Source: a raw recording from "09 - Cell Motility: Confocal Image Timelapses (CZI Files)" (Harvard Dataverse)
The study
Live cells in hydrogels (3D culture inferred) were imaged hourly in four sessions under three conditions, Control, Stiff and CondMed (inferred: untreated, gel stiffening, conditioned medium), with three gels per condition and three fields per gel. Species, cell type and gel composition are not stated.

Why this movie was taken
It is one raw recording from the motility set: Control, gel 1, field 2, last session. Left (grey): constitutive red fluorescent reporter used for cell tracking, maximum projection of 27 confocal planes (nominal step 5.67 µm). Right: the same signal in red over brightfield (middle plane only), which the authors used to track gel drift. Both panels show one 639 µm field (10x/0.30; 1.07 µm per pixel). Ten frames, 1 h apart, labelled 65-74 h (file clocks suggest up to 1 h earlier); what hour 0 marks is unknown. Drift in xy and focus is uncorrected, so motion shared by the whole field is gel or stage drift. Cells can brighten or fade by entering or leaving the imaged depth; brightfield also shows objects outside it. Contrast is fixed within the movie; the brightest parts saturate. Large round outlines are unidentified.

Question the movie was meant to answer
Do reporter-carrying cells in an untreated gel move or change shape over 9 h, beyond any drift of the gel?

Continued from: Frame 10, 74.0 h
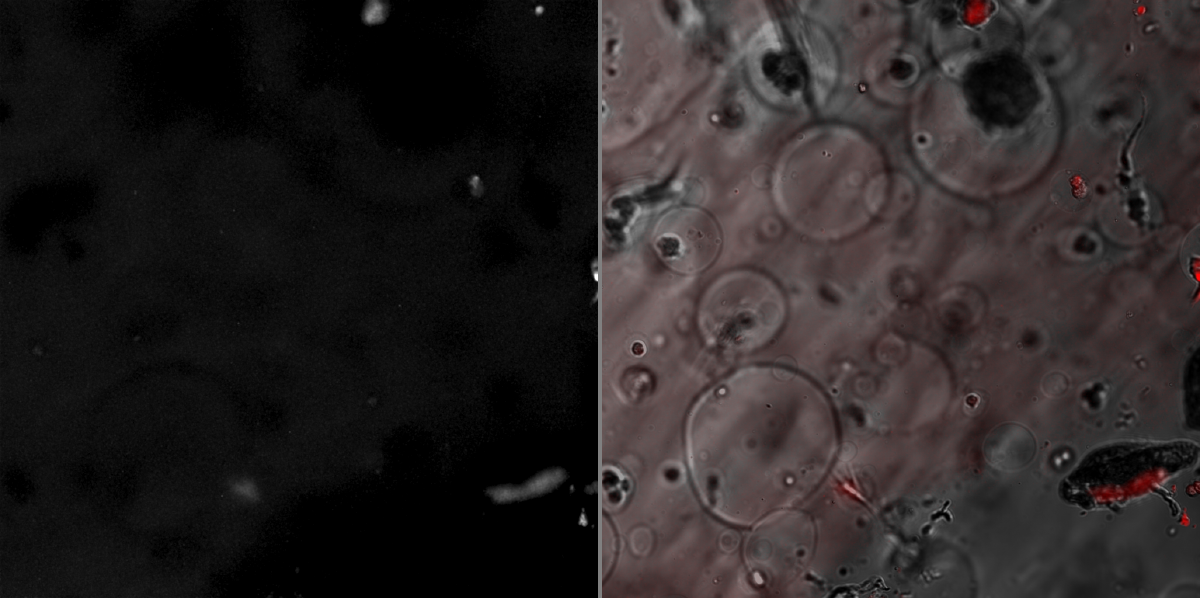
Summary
Labelled cells sit in a gel whose image drifts by roughly 36 µm in total. Another control gel drifts almost identically in the same session, so much of this is probably stage motion. Known 3D motility combines protrusion, grip and contraction; actin, myosin and adhesions are not imaged here, so those mechanisms are inferred. Between 65 and 66 h the polarised cell near the edge lost a process of about 35 µm, and by 67 h it was nearly spherical with one thin spike. It became lumpy at 68 h, put out points at 69 h and lost them by 70 h. Only a sliver stayed in view, but its spike was back from 71 h and a new point appeared at 73 h. Its fate is unknown.

The elongated cell on the dark body shortened from 65 to 68 h, re-extended its tapered end at 69 h, drew in by 71 h, extended 8–9 µm at 73 h and partly retracted at 74 h. It ended shorter, about 85–90 µm against 105–115 µm, though its dimming may exaggerate this, and in nearly the same place. Probably cortical contraction and weakly gripping protrusions alternated. A dim cell became a spindle without travelling. Two unlabelled clumps also worked long processes. The haze and general brightness changes recur in other control gels and are imaging effects.

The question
Partly. Shape change beyond drift is clear in the edge cell (65–70 h) and the elongated cell (throughout), and probable in the dim cell. Sustained migration was not seen. The top cell and small labelled cells moved almost exactly with the gel, and the elongated cell's few-micrometre shift at 70 h mostly undid the change of the hour before. Human eye fibroblasts in collagen likewise extend and retract processes on the spot and rarely migrate [PMC2764386], but the cell type here is not stated.

The limits are few bright cells, one lost at the edge, hourly sampling, possible depth changes and a projection that hides axial movement. Slow or vertical migration therefore cannot be excluded. One field cannot represent untreated gels generally or show what stiffening or conditioned medium does.

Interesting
1. The edge cell rounded, became lumpy, briefly protruded and later showed its spike again (65–74 h). This could be failed spreading, division or early death. Rounding is certain; its cause is not. Loss of adhesion and mitosis both round cells and leave retraction fibres [PMC10165398]. Imaging every 5 min in a larger field with DNA and caspase markers would separate these.

2. Cells lacking detectable reporter are among the most active. The upper dark process reached a round outline at 66 h, faded, crossed its rim at 69 h, withdrew and partly returned. An arm on the opposite side from the edge cell thickened at 71 h and then curved past a small outline, growing 30–35 µm by 74 h. The large dense clump below the top cell shifted and reshaped inside its outline, perhaps passively. Boundaries may act as paths or footholds, and reporter tracking could miss motile cells. Extension is likely, contact in depth uncertain. Brightfield stacks with a membrane dye and gel label would test it.

3. The dim labelled cell in the lower field changed from lobed to star-like by 66 h and to a spindle by 68–70 h, with fine lines running from it. It may be spreading and pulling on the gel while its centre stays within about 3 µm. Confidence is moderate for the shape change, because nearby particles did not sharpen as it narrowed, and low for traction. Single-plane stacks with embedded beads would show protrusion and matrix displacement.

